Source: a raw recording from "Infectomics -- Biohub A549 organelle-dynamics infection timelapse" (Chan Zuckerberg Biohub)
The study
Live A549 human lung adenocarcinoma cells carrying fluorescent reporters are filmed over time on the Mantis label-free and light-sheet microscope, uninfected or infected with Zika virus (MOI 5), as part of an archive on organelle dynamics during infection.

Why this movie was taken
It is one of six uninfected control fields, all from well A2 (no virus or vehicle added); 30 fields from other wells received Zika virus. Fields of one well may overlap. Left panel: fluorescence, green = TOMM20 (mitochondria), magenta = pAL17 (viral infection reporter). From general knowledge, not the record, flavivirus sensors of this kind are anchored in the endoplasmic reticulum and move into the nucleus once cut by the viral protease. Right panel: label-free phase of the same field, one plane. 61 frames, 30 min apart, from 5 h to 35 h after the other wells were infected (taking the archive's time as the first frame); 0.227 µm per pixel. Fluorescence is a projection that may not span the cells' whole depth, shown with fixed contrast and gamma 0.7; the brightest parts can saturate. Bleaching, drift and focus are not corrected. The recording was not selected for any event.

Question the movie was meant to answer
Without virus, how do the cells, their mitochondria and the reporter signal look over this period, and does anything change?

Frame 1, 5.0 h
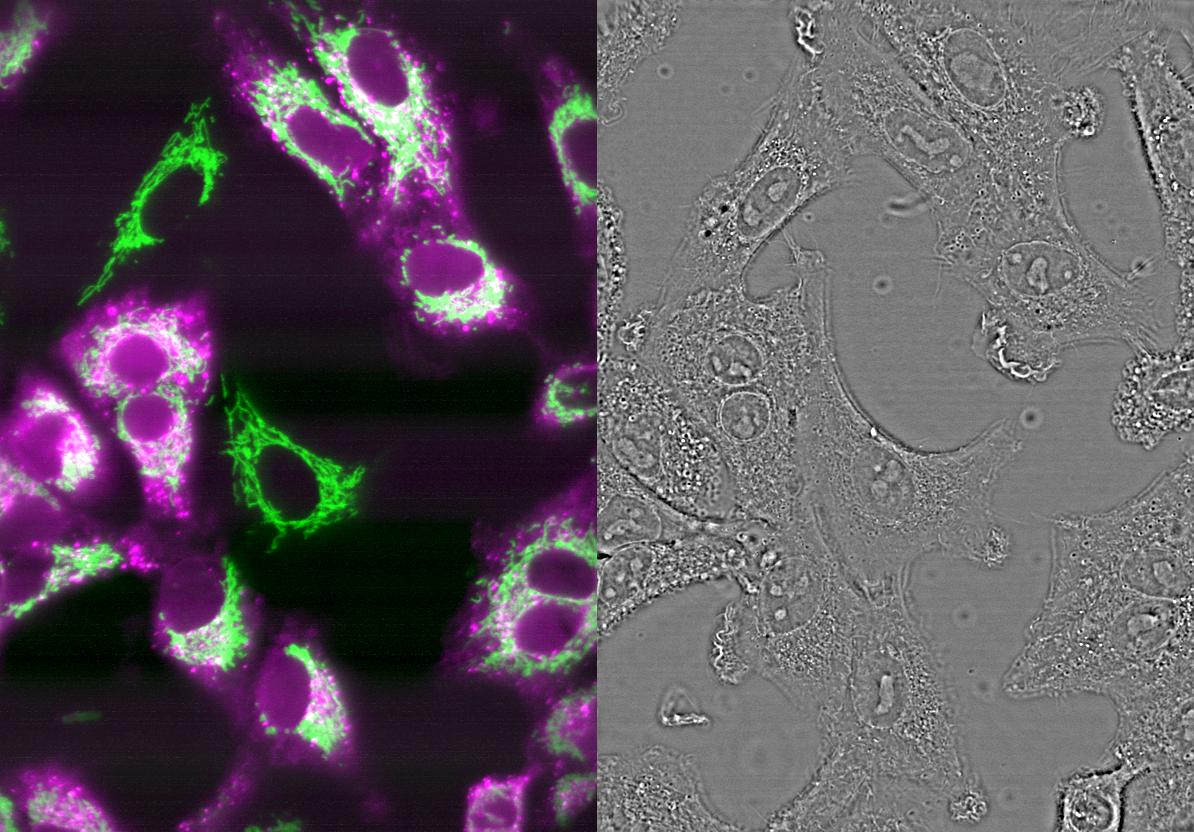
These are A549 cells, a lung adenocarcinoma line that grows as a flat, motile, dividing epithelial layer. TOMM20, a receptor of the import complex in the mitochondrial outer membrane, reports the shape of a network that fusion, fission and transport along microtubules constantly remodel. pAL17 is meant to report infection: sensors of this type typically sit on the ER until a viral protease frees a fragment that enters the nucleus. With no virus present, this field shows how much both signals vary by themselves through growth, migration, division and long imaging.

At the start the cells look healthy and are below confluence. They are well spread, with clear nucleoli and ruffled, probably motile edges next to open substrate. Mitochondria crowd around the nuclei, and in the thinner cells they resolve into long, connected filaments reaching toward the cell tips, with no general fragmentation.

Reporter level differs greatly between cells. Two cells have TOMM20 but almost no pAL17, probably because they never received or have silenced the construct. Most others carry it in the cytoplasm, in bright puncta (perhaps lysosomes or aggregates), and diffusely over the nucleus. Since these cells are uninfected, that nuclear signal must be baseline, from uncleaved or leaked reporter or overlying cytoplasm in the projection, so nuclear signal alone cannot indicate infection.

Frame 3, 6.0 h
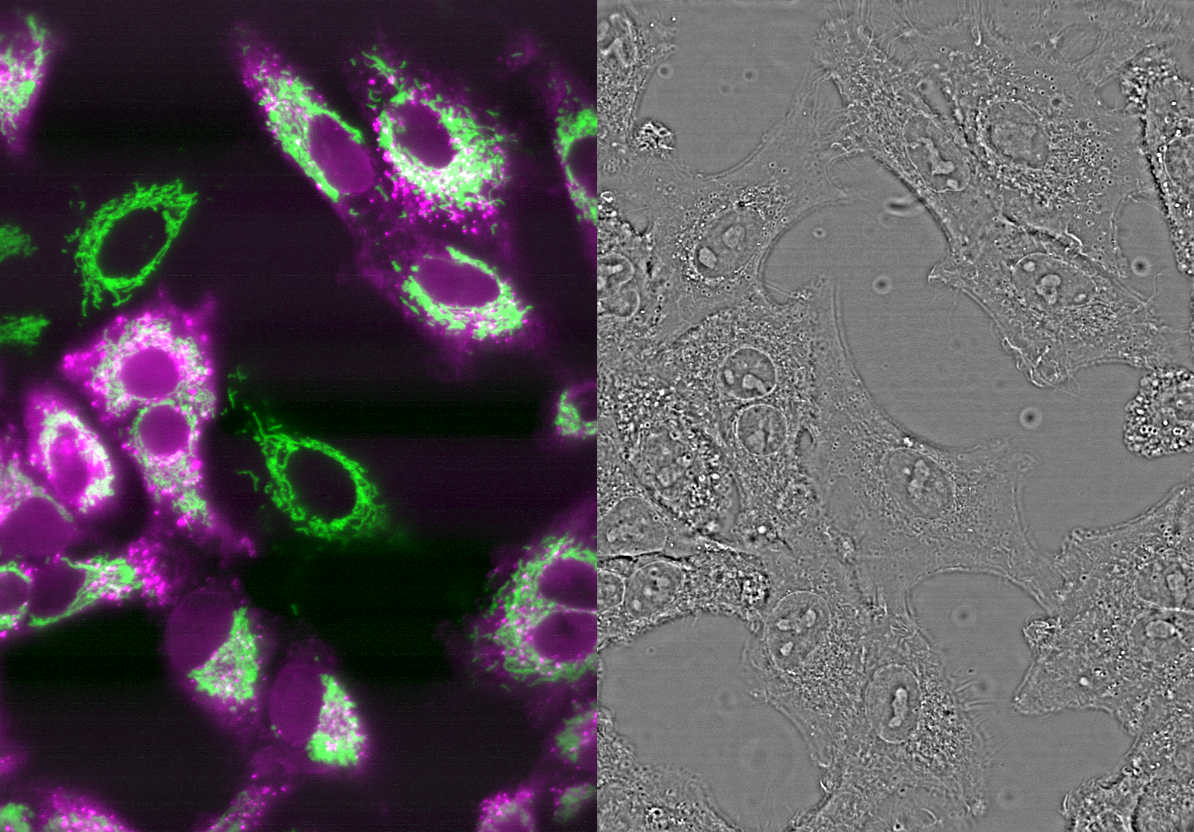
The cells are crawling and respreading, and their mitochondria are being rearranged to follow. Thick, folded ruffles at several free edges are gone within the first half hour, leaving flat lamellae, as expected from rapid actin turnover.

The upper pAL17-poor cell changes most. It broadens from a narrow spindle, and its mitochondria go from a one-sided crescent with a long tail to a ring around the nucleus. The other pAL17-poor cell draws most of its network in around the nucleus, leaving a few short pieces in its trailing arm. The two neighbouring cells below instead gather theirs into a compact mass on one side of the nucleus. Probably microtubule motors and nuclear repositioning drive this, since mitochondria mostly stay filamentous, but fission could contribute to the stray pieces.

A third pAL17-poor cell has moved in at the edge, so such cells are less rare than I said. No cell divides or dies, and none shows a clear gain of nuclear pAL17.

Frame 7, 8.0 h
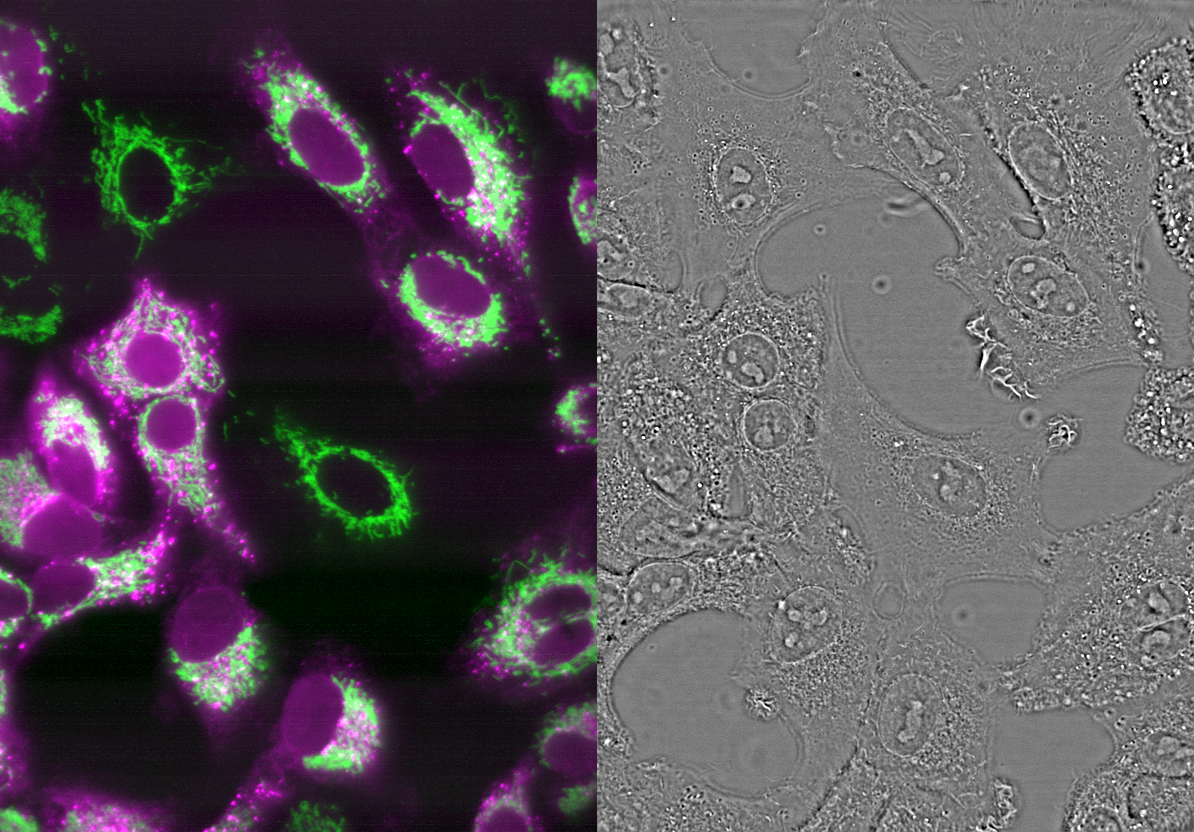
A cell at the edge beside the two elongated neighbours appears to divide, making it this field's first division. It is still spread at 6.5 h, rounded by 7.0 h and replaced by two thick, rounded cells at 7.5 h. By 8.0 h the pair has moved apart, each with its own clump of TOMM20-labelled mitochondria. The chromosomes are not resolved, but this sequence and speed fit mitosis, so the control cells are still cycling.

Elsewhere, mitochondrial layout is reversible. The upper pAL17-poor cell loosens its ring into radiating filaments as it spreads. Of the elongated neighbours, one wraps its network around the nucleus while the other shifts its network to one side. The lower pair keeps its one-sided masses, and the lower pAL17-poor cell advances, trailing a mitochondrial tail. Filaments persist, arguing against general fragmentation.

Even where mitochondria clear away from a nucleus, smooth, sharply bounded pAL17 signal remains. This favours truly nuclear baseline reporter over overlying cytoplasm.

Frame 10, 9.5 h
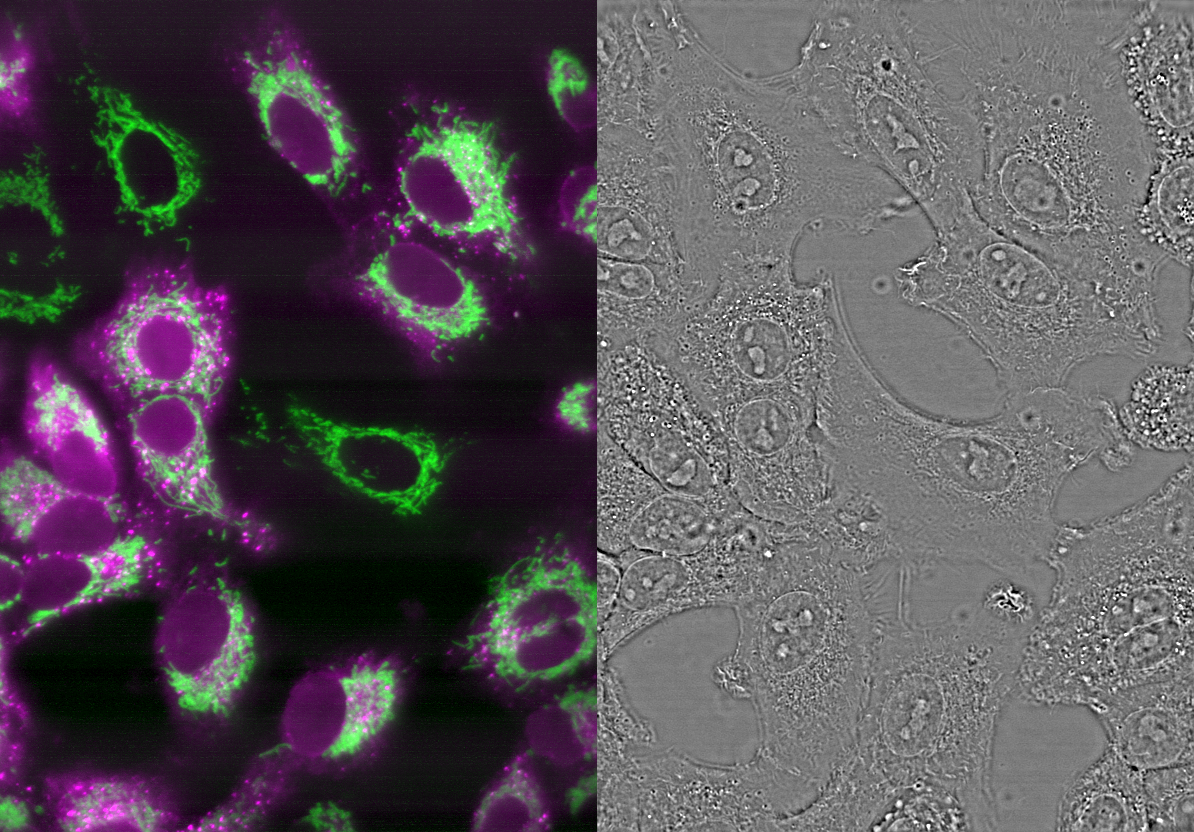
The layer is spreading into its open spaces, and mitochondria keep following cell shape. The lower pAL17-poor cell advances away from the stacked pair and, by 9.5 h, pushes a broad lamella toward the edge cells. Its network stretches along this axis, leaving short pieces in the trailing arm, perhaps because retraction strands or severs them. In the lower stacked cell, long parallel filaments now run into the tapering tail, probably along microtubules.

Polarity around the nucleus stays adjustable. The cell below the elongated neighbours shifts from a partial ring to one-sided at 8.5 h, then begins to re-wrap its nucleus by 9.5 h. One of the lower pair spreads its mass up beside its nucleus.

The presumed daughters remain thick, but the upper now shows a smooth pAL17-positive nucleus, supporting completed mitosis. Another cell rounds up at the field margin, too cropped to call mitotic. The large right-hand cell has two nuclear profiles with mitochondria between them, suggesting binucleation or deep lobing. pAL17 shows no clear nuclear gain.

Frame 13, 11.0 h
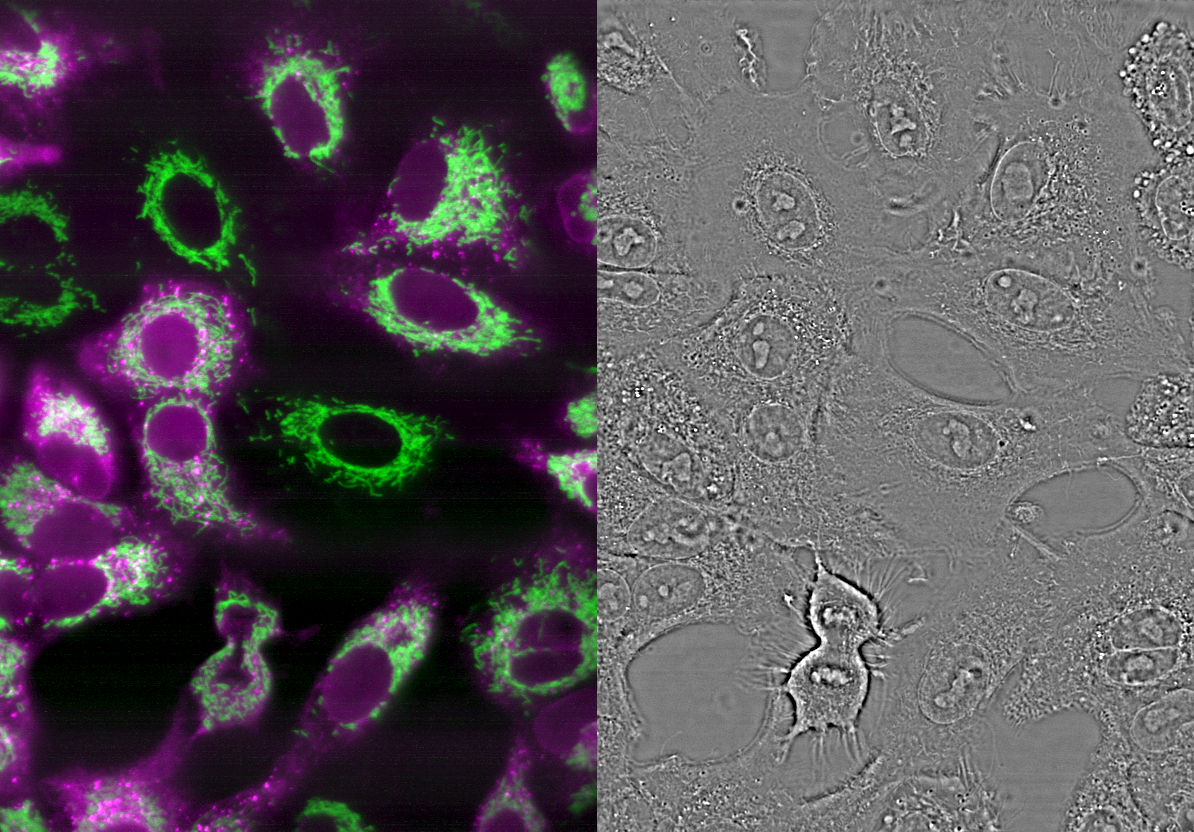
A second division, now much better resolved, takes one of the lower pair from interphase to cytokinesis in about an hour. At 10.0 h its nucleus is smooth and pAL17-positive, with mitochondria gathering around it. By 10.5 h the nucleoli have vanished and the nuclear area has lost its even pAL17 signal except for irregular patches, ringed by filamentous mitochondria, probably because nuclear envelope breakdown is releasing the reporter. By 11.0 h a furrow pinches the cell between two separated bar-like chromosome masses. Retraction fibres still tether it to the substrate, and both daughters inherit mitochondria, though the upper looks smaller. The loss strengthens the case for a truly nuclear baseline pool, and shows mitosis alone can redistribute pAL17.

The central pAL17-poor cell gathers its network into a ring. Long, curled filaments appear in its trailing arm at 10.5 h, weakening my severing idea. Neighbours spread, enclosing the open spaces as smooth oval gaps.

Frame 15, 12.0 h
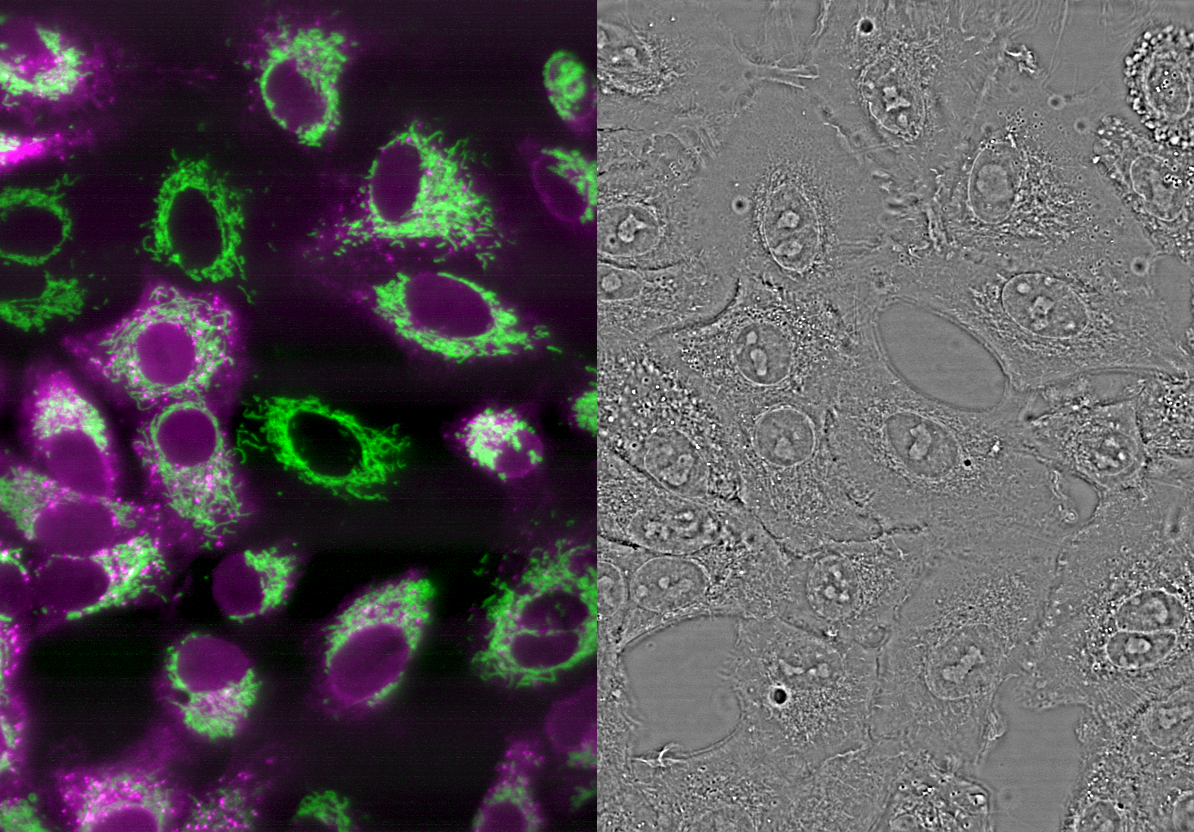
The two daughters have left mitosis and rebuilt interphase nuclei within half an hour of furrowing. By 11.5 h both have flattened and hold round nuclei with smooth pAL17 signal, and by 12.0 h nucleoli are visible. Such rapid refilling suggests that reassembled nuclei import or retain a soluble or cleaved-like fraction of the reporter, with no virus present. The upper daughter keeps the smaller nucleus, consistent with the unequal split. Their mitochondria first lie on opposite, outward-facing sides, probably near the former spindle poles; the upper cell's mass then swings to one side. The lower daughter also holds a round body that excludes both markers, perhaps a vacuole or droplet.

A compact pAL17-positive cell crawls in from the right margin, mitochondria ahead of its nucleus at 11.5 h. Below it, spreading cells have closed most of one oval gap, while the gap above persists. The large right-hand cell's two nuclei now look clearly separate, favouring binucleation over lobing.

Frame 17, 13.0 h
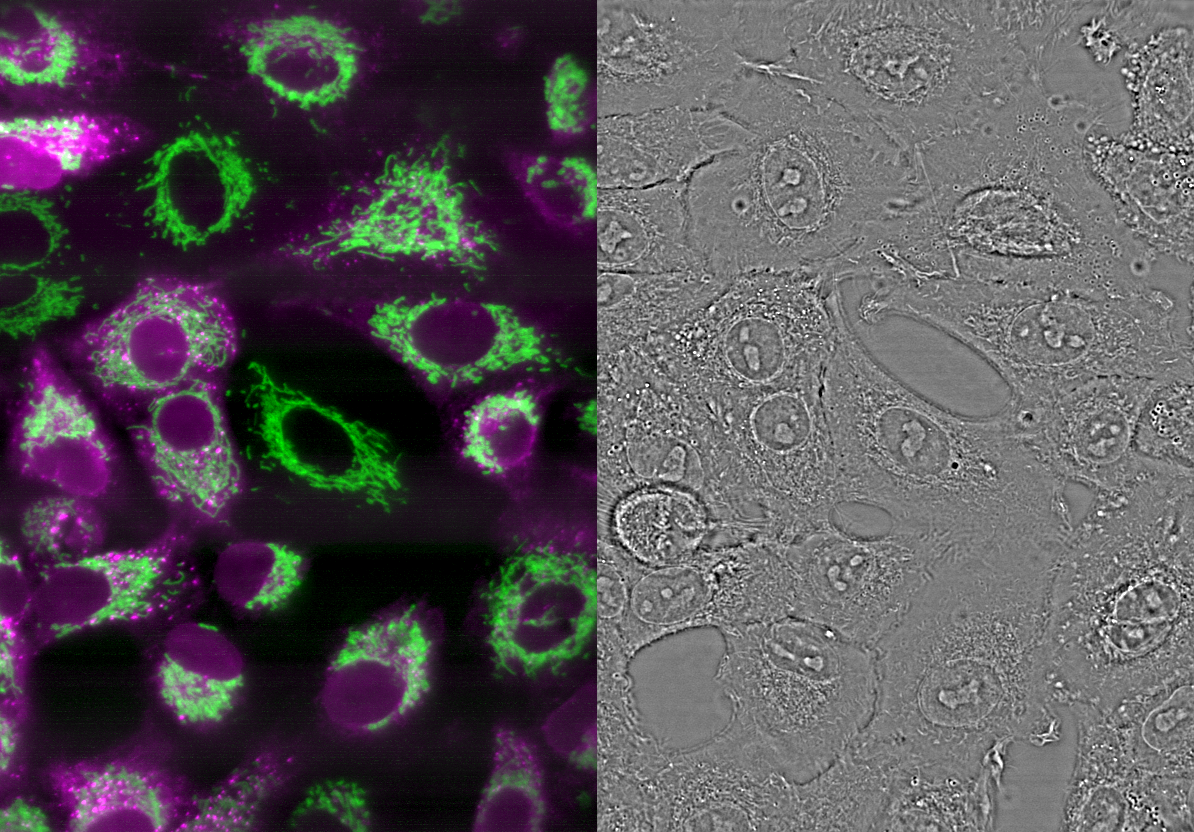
One cell enters mitosis while the rest of the layer keeps spreading. At the left, the pAL17-positive cell below the strongly positive neighbour of the stacked pair is still spread with a smooth nucleus at 12.5 h; by 13.0 h it is a thick sphere tethered by retraction fibres, its even nuclear pAL17 gone and its mitochondria dispersed. At upper right, a cell whose nucleus is distinct at 12.0 h looks superficially similar in fluorescence, because filamentous mitochondria spread over the nuclear area and hide its smooth pAL17. But it stays well spread and keeps a nuclear outline in phase, so its network has probably just moved over or under the nucleus.

The central pAL17-poor cell elongates, combing its ring into parallel filaments toward both ends. Spreading narrows the upper gap, yet a small new gap opens below this cell, so closure is not one-way.

A strongly pAL17-positive cell entering from the left margin has a bright nucleus too, so high expression alone can mimic infection. The presumed droplet in the lower daughter has vanished, so it may have been transient or overlying material.

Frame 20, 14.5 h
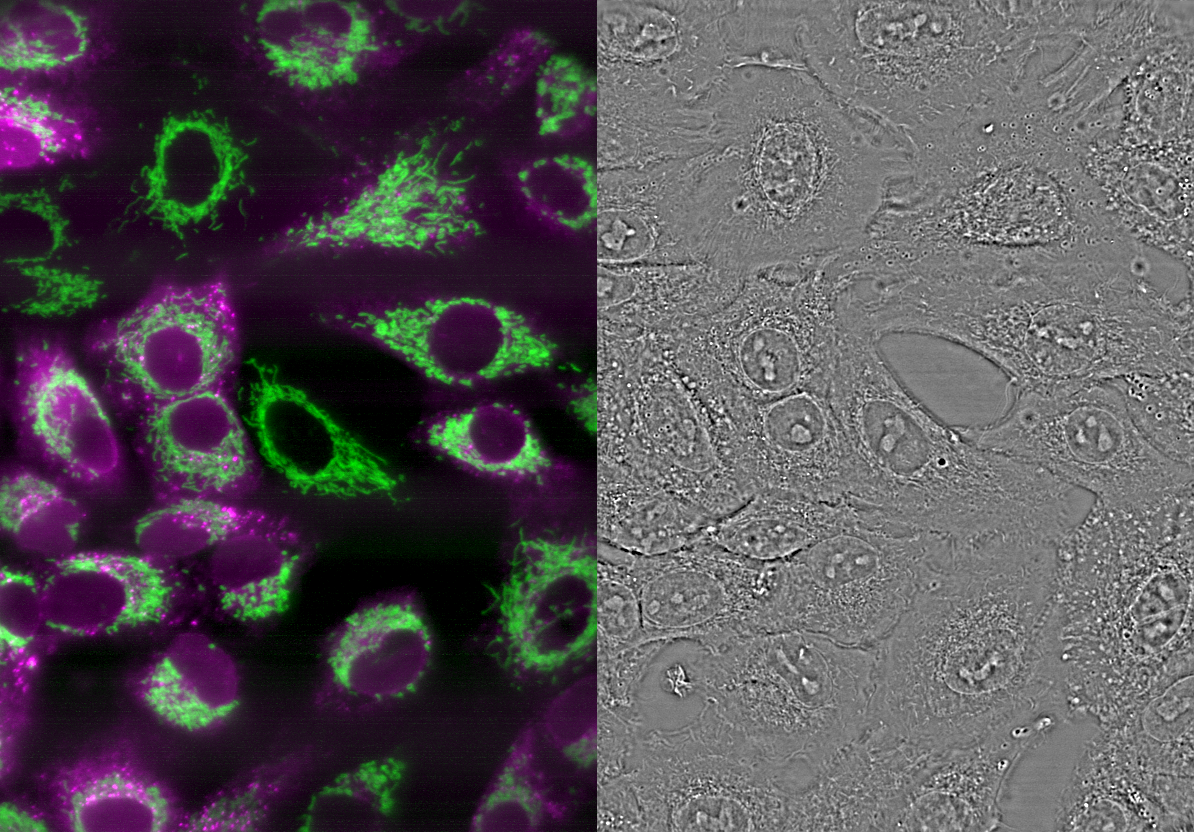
The rounded cell completes mitosis, and its daughters rejoin the layer quickly. By 13.5 h two thick daughters lie side by side, joined at a narrow waist, each with mitochondria and bright pAL17 puncta. By 14.0 h both are flattening around smooth pAL17-positive nuclei, and by 14.5 h they are nearly as thin as their neighbours. This repeats the previous division, so nuclear loss and refilling of baseline reporter looks like a regular part of the uninfected cell cycle.

The upper-right cell, in contrast, stays spread with long filaments still lying across its nuclear area, so its obscured nucleus is not followed by division.

Spreading cells close the small gap below the central pAL17-poor cell and shrink the large lower-left one, while the oval gap persists. Mitochondria still adjust: the lower stacked cell draws its tail network in as it shortens, and the cell that crawled in from the right turns a one-sided mass into extensions on both sides of its nucleus. Networks remain filamentous.

